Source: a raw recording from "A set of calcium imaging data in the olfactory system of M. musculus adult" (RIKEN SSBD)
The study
Two-photon GCaMP imaging in living adult mice of olfactory sensory neurons, their axon terminals in olfactory bulb glomeruli, and mitral/tufted cells. The collection compares activity during nasal airflow (natural breathing, artificial sniffing or continuous flow) and during odors at several dilutions.

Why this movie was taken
It is one trial of a concentration series with acetophenone and guaiacol, not chosen for what it shows. The mouse is tracheotomized; artificial sniffing runs at one cycle per 0.6 s (inferred). GCaMP3 (brighter when calcium rises) is in mitral/tufted cells, inferred to be dendrites in glomeruli. Odor: acetophenone 1:2700, read from the file label. Both panels show the same 509 x 24 µm strip (0.66 µm per pixel, enlarged 3x). Top: fluorescence in gray, fixed contrast. Bottom: dF/F against the mean of 48-53 s, blurred by 4 µm: black no change, red +30%, yellow +80%, white +150% or more, blue -25%, cyan -50%. The 207 frames, 0.106 s apart, each average 3 scans and cover 48.0-69.8 s of a 73 s recording. Odor times were not recorded; onset near 55 s is inferred from sampled trials of the series, and the offset is unknown. No motion or bleaching correction; apparent changes may include movement or drift.

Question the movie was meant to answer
Does calcium signal in this strip change around the odor period, where, in which direction and with what timing, including any relation to the sniff cycle?

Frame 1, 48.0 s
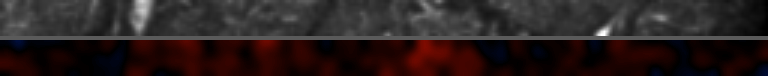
Mitral and tufted cells, the output neurons of the olfactory bulb, are being filmed here, probably through the dendritic tufts they send into glomeruli. In each glomerulus, sensory axons expressing one receptor type release glutamate onto these tufts, while periglomerular and short-axon cells add inhibition. Depolarization and spikes admit calcium, which GCaMP3 reports with a lag of a few hundred milliseconds. Because nasal sensory neurons also respond to airflow pressure, each artificial sniff, about every 0.6 s, can drive the tufts without odor. The trial asks how dilute acetophenone changes that ongoing activity, by exciting some glomeruli, suppressing others or altering sniff locking.

The network is now in its pre-odor state, if the inferred onset is right. The strip shows mottled, neuropil-like fluorescence with a few much brighter structures, perhaps thick dendrites or strongly expressing cell parts, and dark gaps that could be vessels or weakly labelled tissue. Resting brightness mixes expression with calcium, so it does not rank activity. Calcium signal is slightly above the baseline mean across much of the strip, most clearly in one patch midway between the brightest structures, and slightly below it in small spots. This could be the active phase of a sniff, but noise, movement or early bleaching could also produce it, and one frame cannot separate them.

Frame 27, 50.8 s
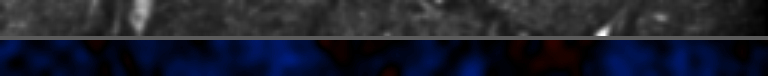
The mitral and tufted dendrites are still in their inferred pre-odor state, and their calcium signal is rhythmic rather than steadily raised. Tissue at the far end and beside the broad bright structure rises at about 48.1, 48.7, 49.2, 49.8 and 50.4 s and dips between, most recently at 50.8 s. That is one cycle per 0.6 s, as expected if each sniff briefly drives sensory axons and their tufts; in other work, respiration-locked bulb activity is attributed mainly to sensory neurons responding to air pressure (PMC8007577). Peak-to-trough swings are about 8-12% there and toward the opposite end, but only about 1% in the zone just before the slanting process. This unevenness argues against pulsation or movement of the whole tissue, though local shifts remain possible.

The central patch behaves differently: it stays slightly raised at 48.4 s while its neighbours dip, then sinks from about 8% above baseline to near it within a second. That points to a transient extra event, perhaps spontaneous, on top of the sniff response. The alternation also argues against bleaching as the main cause.

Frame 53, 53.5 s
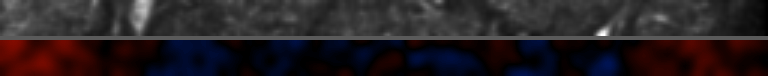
The mitral and tufted dendrites are still in their inferred pre-odor state, cycling through modest rises and falls in calcium with no lasting change. After the low at 50.8 s, signal at both ends peaks near 51.1, 51.7, 52.2, 52.9 and 53.5 s, with troughs midway between, so the 0.6 s sniff cycle is repeated without a miss. A slower rhythm of about 2 s would not give these closely spaced peaks. Sniff locking without odor is therefore well supported for these tufts, although no airflow record confirms it.

The tissue does not rise together. The two ends and the tissue beside the broad bright structure swing most, while the middle swings about half as much and the zone before the slanting process hardly at all. At 53.5 s the far end reaches about 10% above baseline and the opposite end about 5%, but the tissue between the broad bright structure and the middle barely rises. Glomeruli probably differ in airflow-driven input, local inhibition or timing. This uneven pattern argues against a uniform brightness fluctuation. The stronger rise at 53.5 s precedes the inferred odor onset and cannot be called an odor response.

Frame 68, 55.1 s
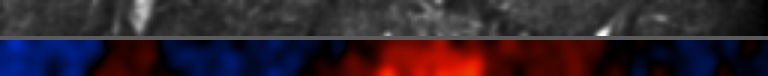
Mitral and tufted dendrites in the middle of the strip have abruptly become active, probably because the first odor-laden sniff has recruited their glomerulus. Their calcium signal was slightly below baseline at 54.8 s and averages about 20% above it at 55.1 s, with spots at 30-40%, well beyond the earlier swings. Raw fluorescence brightens too while nearby structures hold position, arguing against movement. The strongest zone is about 70 µm wide, the size of one glomerulus. The weaker rise of about 10% beside it, toward the slanting bright process, starts in the same frame and could be a second, less sensitive glomerulus or out-of-focus signal. Timing matches the inferred onset, but a single frame cannot exclude a spontaneous burst.

The far end beyond the broad bright structure is about 10% low, but was similarly low in the sniff trough at 54.4 s, so lateral inhibition is not shown.

The sniff cycle continued until now, with the last peak of the tissue beside the broad bright structure near 54.6 s. The middle glomerulus switches on about 0.5 s later, on the rise expected for the next sniff.

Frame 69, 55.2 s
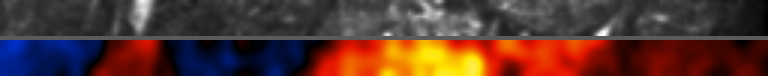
The mitral and tufted tufts in the middle glomerulus are still being driven hard, their calcium signal climbing from about 20% to more than 60% above baseline in one 0.1 s step, and to 80-100% in the strongest spots. Such a steep rise suggests a dense, synchronous burst of sensory input, probably the same first odor-laden sniff, with GCaMP3 still catching up with the spikes.

Dendrites on both sides have joined. Next to the core, toward the broad bright structure, tissue that was near baseline is now up about 30% and brighter in raw fluorescence too; the zone toward the slanting process has also strengthened, from about 10% to 30%. These may be neighbouring glomeruli with weaker or later input, though out-of-focus light from the core could contribute. The broad bright structure itself is up about 17%, and dendrites beyond the slanting process have gone from just below baseline to about 10% above. Both exceed their pre-odor peaks of about 5%, so the recruitment probably reaches them too.

The far end beyond the broad bright structure remains about 10% below baseline, so recruitment is selective. Its dip matches pre-odor troughs and does not yet show inhibition.

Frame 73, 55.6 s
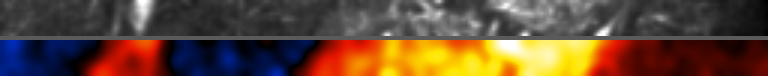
The mitral and tufted tufts of the middle glomerulus have passed their first peak while a second glomerulus overtakes them. The core averages about 85% above baseline at 55.3-55.4 s, then eases to about 65-70% by 55.6 s, probably as the sniff's sensory drive wanes, perhaps helped by local inhibition. The neighbouring zone, about 70 µm wide and ending at the slanting process, climbs throughout, from about 30% to 100%. Rising while the core falls, it cannot be mainly spillover, and a weaker, less sensitive glomerulus no longer fits. It is probably a separate glomerulus with slower-building input, or one dominated by mitral rather than tufted dendrites.

Dendrites beyond the slanting process give their own brief response, peaking at about 17% near 55.3 s and falling to about 8% by 55.5 s. This is roughly three times their pre-odor peaks and may be their first odor-laden sniff. The broad bright structure also keeps climbing, to nearly 30%.

Tissue on both sides of that structure stays about 5-10% low throughout, skipping the sniff peak due near 55.2 s. That hints at lateral inhibition or lost airflow drive, but only about one sniff cycle has passed.

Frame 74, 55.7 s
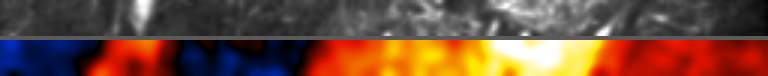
Mitral and tufted dendrites beyond the slanting process are responding again, and more strongly, probably as the next sniff arrives, about 0.6 s after the first response. Their calcium signal jumps from roughly 10% to 25% above baseline in one frame, already passing their brief peak of about 17% near 55.3 s. The rise spans the whole end of the strip, about 110 µm, which suggests shared synaptic input rather than a small shift of one bright process. It may be a sniff-locked rise enlarged by odor, but one step cannot show that it will repeat.

The second glomerulus climbs further, to about 125% on average, while the earlier core keeps easing, to around 60%. The core has not yet reactivated with this sniff, so slow recruitment could also explain the rise beyond the slanting process.

The broad bright structure is nearly 30% up in both frames, so it is among the excited elements, while its flanks remain about 5-7% low. Suppression, if real, is therefore patchy, consistent with local inhibition but not proof of it.

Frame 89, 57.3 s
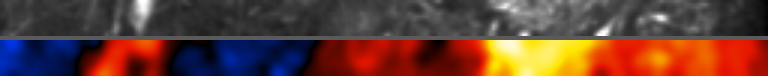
Mitral and tufted dendrites in this strip have now split into distinct response types, although the odor is probably still present. The middle glomerulus responded transiently: its calcium signal falls from about 60% above baseline to about 30% by 56.2 s, rebounds slightly with the next sniffs, and reaches roughly 15% by 57.3 s. Sensory adaptation, presynaptic inhibition of its axons or local inhibition could explain this. Its neighbour reaches about 135% at 56.4 s and still peaks near 130% at 57.0 s, pulsing with each sniff, so fading is not general.

Dendrites beyond the slanting process peak at 55.9, 56.5 and 57.1 s, at about 40, 57 and 57%, with dips to about 25-35% between. That 0.6 s spacing supports sniff-locked drive enlarged by odor.

Tissue flanking the broad bright structure stays about 3-8% low. This is no lower than its pre-odor troughs; what it has lost is most of each sniff peak. Lateral inhibition could do this, but in other work suppressed calcium in mitral/tufted dendrites nearly always came with reduced glutamate input (PMC8059884), so weaker sensory drive is equally plausible. The structure itself remains about 30% up, arguing against bleaching.

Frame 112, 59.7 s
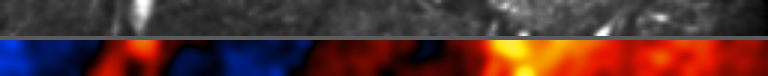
The mitral and tufted dendrites are still in odor-evoked activity, but excitation is weakening sniff by sniff. In the second glomerulus, successive sniff peaks fall from about 110% above baseline at 57.6 s to about 80% at 59.4 s, and the troughs fall in parallel, reaching about 60% by 59.7 s. It falls most toward the slanting process, so its dendrites may not share equal input. Sensory adaptation, growing presynaptic inhibition or falling odor could explain this; because peaks and troughs decline together, sampling phase cannot.

Beyond the slanting process, dendrites peak at 57.7, 58.3, 58.9 and 59.5 s and dip to about 30% between. Every sniff is followed, which strengthens the case for sniff locking, and the peaks fall only from about 57% to 50%. The middle glomerulus also pulses, from 27% at 57.7 s down to about 15% at its latest peak.

The inner flank of the broad bright structure returns to about baseline at each sniff peak from 57.6 s on, then dips to 6-8% below. Its suppression therefore comes and goes within each cycle. The far end stays 5-10% low with almost no pulsing, while the structure itself stays raised, so any inhibition is local.

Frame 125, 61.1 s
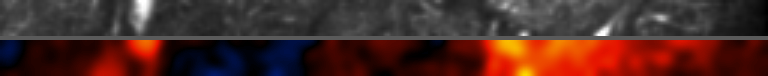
The mitral and tufted dendrites follow the sniff cycle through 60.7 s, but their odor-evoked drive now appears to be collapsing. The second glomerulus peaks at about 78% above baseline at 60.1 s and 76% at 60.6 s, with a trough near 53% between, so it continues the slow decline of earlier sniffs. By 61.1 s it is at about 44%, below any earlier trough of the response, where the next sniff should be lifting it. Dendrites beyond the slanting process peak at 60.1 and 60.7 s, again 0.6 s apart, then drop to roughly 15%. The broad bright structure falls too, from about 28% to 20%.

The far end beyond that structure does the opposite. It stays about 8-11% low until 60.9 s, then rises just above baseline at 61.1 s. Bleaching cannot explain that recovery. The rise falls close to the time expected for a sniff, so airflow has probably not stopped. Odor leaving the nose would reduce excitation and free the far end together, so this may be the offset, but one frame could also be a stray swing. The inner flank has not recovered with it, at about 3% low.

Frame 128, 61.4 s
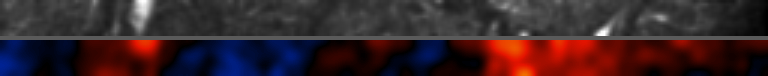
The mitral and tufted dendrites seem to have lost their odor drive: the peak expected around 61.2-61.3 s from the sniff rhythm does not appear in the excited glomeruli. The second glomerulus instead falls smoothly from about 44% above baseline to 26%, lowest beside the slanting process, where it reaches about 15-20%. Dendrites beyond that process fade to about 7%. A steady decay suggests GCaMP3 and calcium relaxing after input stops, making odor offset more likely.

The far end peaks at about 5% near 61.2 s, just where a sniff is due, then drops to a few percent below baseline. Its first airflow-like swing since odor onset thus returns as the odor peak goes missing elsewhere, which argues against a weak or delayed sniff. The inner flank makes only a faint bump and sinks to about 6% low, so release is uneven. Part of the middle glomerulus dips below baseline, in a between-sniff trough or from lingering inhibition.

The broad bright structure falls as well, from about 21% to 14%, half its earlier level. Its signal therefore follows the odor-driven decay, and it probably belongs to the odor-excited dendrites or cells.

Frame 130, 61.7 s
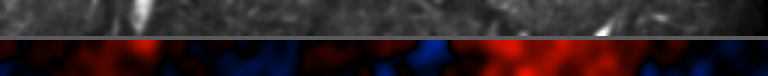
The mitral and tufted dendrites continue to relax from the odor response, with no new sniff-driven peak in the excited glomeruli. The second glomerulus evens out from about 26% to 18% above baseline, its strongest spots fading most, consistent with calcium clearance and slow GCaMP3 decay once sensory input has dropped. The broad bright structure fades alongside it, to about 9%. Dendrites beyond the slanting process return to baseline, with small patches below it. That is no larger than pre-odor swings, so post-odor inhibition is not shown.

The suppressed tissue moves the other way. In one step to 61.7 s, the far end rises from a few percent low to slightly above baseline, and the inner flank recovers from about 8% to 2% low. The far end's last peak came near 61.2 s, so airflow-driven sniff activity may be returning there while odor excitation fades. This makes odor loss more likely than a halted sniff, and inhibition may be lifting. The middle glomerulus averages near baseline, but one part of it stays about 10% low, so recovery is uneven.

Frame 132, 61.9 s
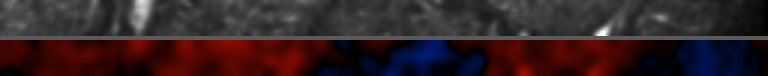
The mitral and tufted dendrites around the broad bright structure are regaining a sniff-like rise just as the odor-excited glomerulus quiets. The inner flank climbs from about 2% below to 12% above baseline, mostly in one 0.1 s step, and the far end follows to about 7%. This comes about 0.6 s after the far end's last peak and resembles the pre-odor peaks on this side, though the inner flank's is already higher than any of those. Airflow is probably driving these tufts again, with inhibition lifted as odor leaves; a rebound could add to it. One cycle cannot yet show lasting recovery.

The second glomerulus keeps decaying, from about 18% to 9%, without a new peak. Its neighbour, the early-responding middle glomerulus, averages about 3% low with a spot near 10%, and parts of the tissue beyond the slanting process also dip about 5%. Those once-excited zones may be in after-inhibition or adapted, but the dips are still small. Opposite changes across the strip argue against uniform drift.

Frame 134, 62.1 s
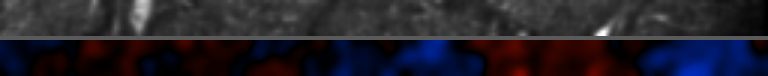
The mitral and tufted dendrites around the broad bright structure are falling back after their sniff-like rise. The inner flank drops from about 12% above baseline to 2%, and the far end from 7% to baseline, within 0.2 s. So brief a rise fits returning airflow-driven activity better than a sustained release from inhibition. The structure itself has lost its odor-period elevation of nearly 30%, falling steadily since 60.6 s to about 2%. It decays a little more slowly than the second glomerulus, as expected of an odor-excited element relaxing.

The middle glomerulus averages about 5% low, sinking slowly through both the rise and the fall of its neighbours, with one part near 10-15%. It has been partly low since 61.4 s, longer than one sniff cycle, so a trough alone no longer explains it; after-inhibition, adaptation or a shift in depth could.

Dendrites beyond the slanting process sink further, to about 7% low, perhaps a trough deepened by after-inhibition, but this dim tissue is noisy. The second glomerulus keeps only about 6%, a slow calcium tail without a new peak.

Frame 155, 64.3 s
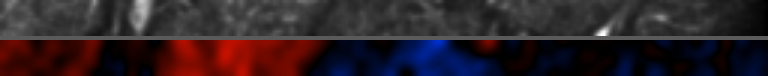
The mitral and tufted dendrites beside the broad bright structure have resumed sniff-like pulsing, now somewhat stronger than before odor. The inner flank averages about 20% above baseline at 62.4, 63.1, 63.6 and 64.2 s, near 30% in its brightest spots, and falls to 0-4% between. These peaks continue the 0.6 s rhythm, and raw fluorescence brightens with them. Peak to trough is about 17%, roughly one and a half times the pre-odor 11-12%, and the troughs no longer reach the pre-odor 6% below baseline. Airflow alone at its old strength does not explain this: rebound or lifted inhibition probably enlarges each sniff and raises the level between sniffs. The far end pulses in step with its pre-odor swing of about 11%.

The middle glomerulus stays about 5-9% low at every phase, with a spot at 10-20%, and its own sniff swing has shrunk from about 5% to 1.5%. Lasting inhibition or adapted sensory input is likely. Its neighbour has returned to baseline apart from a small raised spot at their border. Dendrites beyond the slanting process remain about 6-10% low until 64.1 s, then near baseline at 64.3 s, perhaps a sniff peak.

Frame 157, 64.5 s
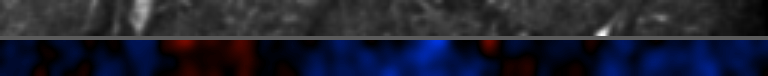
The mitral and tufted dendrites are in the falling phase of a sniff cycle. At the inner flank of the broad bright structure, calcium signal drops from about 17% to 8%, then 2% above baseline within 0.2 s. The far end falls in step, from about 8% above to slightly below. The flank's trough is like the preceding ones, still above its pre-odor troughs of about 6% below baseline.

Dendrites beyond the slanting process also sink back to about 7% low. Their near-baseline value at 64.3 s was probably a sniff peak, not the end of after-inhibition.

The inner flank halves in about 0.1 s, faster than the second glomerulus faded after odor (about 0.35 s). Purified GCaMP3 can release calcium with a half-time near 130 ms (PMC4630588), so the fall is close to the indicator's limit and a small depth shift could add to it. However, bright processes hold their lateral position and the second glomerulus changes by only 1-2% meanwhile, so a shift would have to be local. The middle glomerulus stays about 5-10% low, so its depression still outlasts the sniff rhythm.

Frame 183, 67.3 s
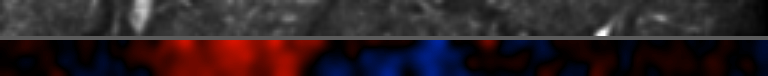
The mitral and tufted dendrites beside the broad bright structure remain locked into a strong post-odor sniff rhythm. The inner flank's calcium signal peaks at about 17% above baseline at 64.8 s, 20% at 65.5, 66.0 and 66.6 s and 18% at 67.2 s, an unbroken run of 0.6 s cycles. It falls to 0-4% in each trough. Sniffs thus still lift these tufts well above pre-odor peaks of about 6% more than five seconds after odor loss, so a brief rebound is a less likely explanation than slowly fading disinhibition or a slow change in airflow input. The far end pulses too, but its peaks shrink from about 7% to 1% as its mean drifts down.

Dendrites beyond the slanting process reach baseline at each peak from 65.5 s on and sink 6-9% between, so their after-inhibition is probably easing.

The middle glomerulus's core stays about 6-10% low, with a spot at 10-20%, and pulses by only about 2%, less than half its pre-odor swing. It is therefore depressed but not wholly silent. Its lost pulsing argues against simple drift.

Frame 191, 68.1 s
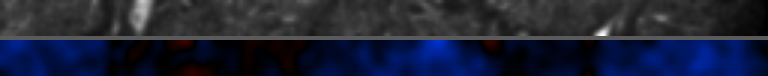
The mitral and tufted dendrites beside the broad bright structure complete another sniff-like cycle. The inner flank's calcium signal falls from about 17% above baseline at 67.3 s to 2% at 67.6 s, climbs back to 17% by 67.8 s, then returns to baseline by 68.1 s. Peaks about 0.6 s apart fit the sniff rhythm. Both parts of the response differ from the pre-odor state: each sniff adds about 17% instead of 11-12%, and the troughs stop near baseline instead of 6% below it. A larger response to each sniff and a somewhat raised level between sniffs both fit lifted inhibition or stronger airflow drive.

At 67.6 and 68.1 s both ends also dip, to about 6-10% low, as they did between sniffs before odor. The second glomerulus stays within about 2% of baseline through the same cycle, so pulsation or a depth shift of the whole tissue is unlikely.

Dendrites beyond the slanting process stay about 4-5% low at this peak after touching baseline at the last, so their recovery is incomplete. The middle glomerulus's core remains 6-9% low throughout.

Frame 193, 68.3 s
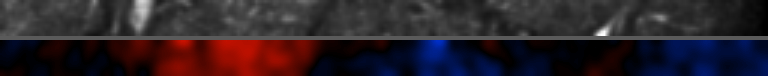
The mitral and tufted dendrites beside the broad bright structure are being driven by another sniff. The inner flank's calcium signal goes from about baseline at 68.1 s to 6% at 68.2 s and 17% at 68.3 s, with raw fluorescence brightening slightly. It is still rising about 0.5 s after the 67.8 s peak, so the next peak should fall close to the 0.6 s rhythm.

The pulsing zone is about 90 µm wide, with a fairly sharp edge toward the middle glomerulus. Mouse glomeruli have a median effective diameter near 78 µm (PMC12686850), so this is probably one glomerulus whose tufts share the same airflow-sensitive input, or parts of two.

The far end climbs from about 8% low to baseline, and dendrites beyond the slanting process recover only partly, from about 10% to 5% low. That smaller shared rise is probably the same sniff drive. The middle glomerulus's core stays about 5-9% low and the second glomerulus hardly moves, so the rise does not reach everywhere, and local depression of the middle glomerulus persists.

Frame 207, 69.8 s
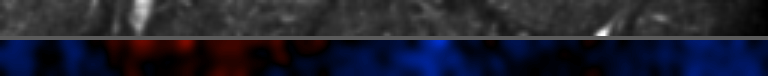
The mitral and tufted dendrites beside the broad bright structure still follow the sniff rhythm, but their drive is probably weakening toward the pre-odor level. The inner flank's calcium signal peaks at 68.4, 69.0 and 69.6 s, at about 18, 14 and 15% above baseline, and falls to about baseline between; it is down to 3% at the end. These times fit a 0.6 s cycle, and the peaks no longer reach the earlier 20%. Lifted inhibition or increased airflow drive may be slowly fading, though the response is still above its pre-odor peaks of about 6%. The far end shares these peaks.

The middle glomerulus's core stays about 6-9% low eight seconds after probable odor loss, with a spot at 10-20%, and dendrites beyond the slanting process mostly remain 3-9% low. The second glomerulus, excited most of all, is back within about 2% of baseline. Odor thus seems to leave different aftereffects: depression in some excited glomeruli but not others, and enhanced sniff responses where sniff peaks had been suppressed. A slow change in depth could exaggerate the depression, but would not explain why the middle glomerulus has also lost most of its pulsing.

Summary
Mitral and tufted cells receive sensory input in glomeruli, where local interneurons add inhibition; GCaMP3 reports the resulting calcium in what are probably their dendritic tufts. Before odor (48.0-55.0 s), most tufts swing by about 5-12% every 0.6 s, probably with each sniff, but the zone before the slanting process barely moves. At 55.1 s the middle glomerulus activates abruptly, averaging about 85% above baseline by 55.3 s, then fades to roughly 15% by 57.3 s. Its neighbour starts at the same time but climbs more slowly, to about 135% at 56.4 s, then declines sniff by sniff to about 75% at 60.6 s. Dendrites beyond the slanting process respond from the first odor sniff and pulse to nearly 60%; the broad bright structure rises to about 30%. Tissue flanking it loses most of its sniff peaks and stays about 3-10% low. Excitation collapses from 61.0 s, probably because odor leaves, while sniffing continues. From 61.9 s the inner flank pulses to about 20%, weakening by 69.8 s. The middle glomerulus instead stays about 5-10% low to the end.

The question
Yes: calcium clearly changes around the inferred odor period. It rises in the middle glomerulus (from 55.1 s, peak 55.3 s), its neighbour (from 55.1 s, peak 56.4 s), the broad bright structure and dendrites beyond the slanting process (first peak 55.3 s). It falls modestly in the far end and inner flank, to about their pre-odor trough level, from 55.1 to about 61 s. Sniff locking is well supported: one 0.6 s rhythm runs through the movie without losing phase, at the flank and far end before and after odor and at the excited zones during it, where each sniff adds about 25%. Without airflow or odor records, absolute sniff phase, latency and odor offset stay uncertain. Lateral movement is below about 0.5 µm and the second glomerulus stays still outside the odor period, so whole-tissue motion is unlikely, but depth shifts and bleaching are uncorrected. One trial without a blank cannot prove acetophenone caused each change.

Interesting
1. Adjacent glomeruli respond differently: the middle one peaks early and fades within about 2 s, its neighbour builds over about 1 s and fades slowly. Receptor affinity, adaptation, presynaptic inhibition or mitral-tufted composition could explain this. The early transient also appears in this site's acetophenone 1:300 and 1:8100 trials, but with guaiacol (1:100, 1:2700) the same zone reaches only about 30-35%, so the pattern depends on odor. I am confident of the time courses, not of the cause or the glomerular borders. Test by imaging sensory axon terminals and tufts in the same glomeruli.

2. The inner flank loses part of its sniff peaks during odor, then swings about one and a half times as much as before, from a raised trough. Lifted inhibition, rebound or stronger airflow drive could produce this. In other work, suppressed mitral/tufted calcium usually came with reduced glutamate input (PMC8059884), so the change may lie in the sensory axons. The enlargement recurs in the four other trials compared, with either odor. I am confident of it, less so of its source. Test with recorded airflow, glutamate imaging, airflow pauses and local GABA receptor block.

3. The middle glomerulus stays depressed for about eight seconds after probable odor loss, and its sniff swing falls from about 5% to 2%, while its neighbour returns to baseline. Adaptation or lasting inhibition could explain this; sensory adaptation lasting minutes is known after 30 s of odor (PMC4585128). The depression also follows guaiacol, which excites this zone less. My confidence is moderate, because its lost pulsing and the recurrence across trials argue against drift, but no odor-free trial was compared. Test with blank trials, longer recordings and a probe odor pulse.

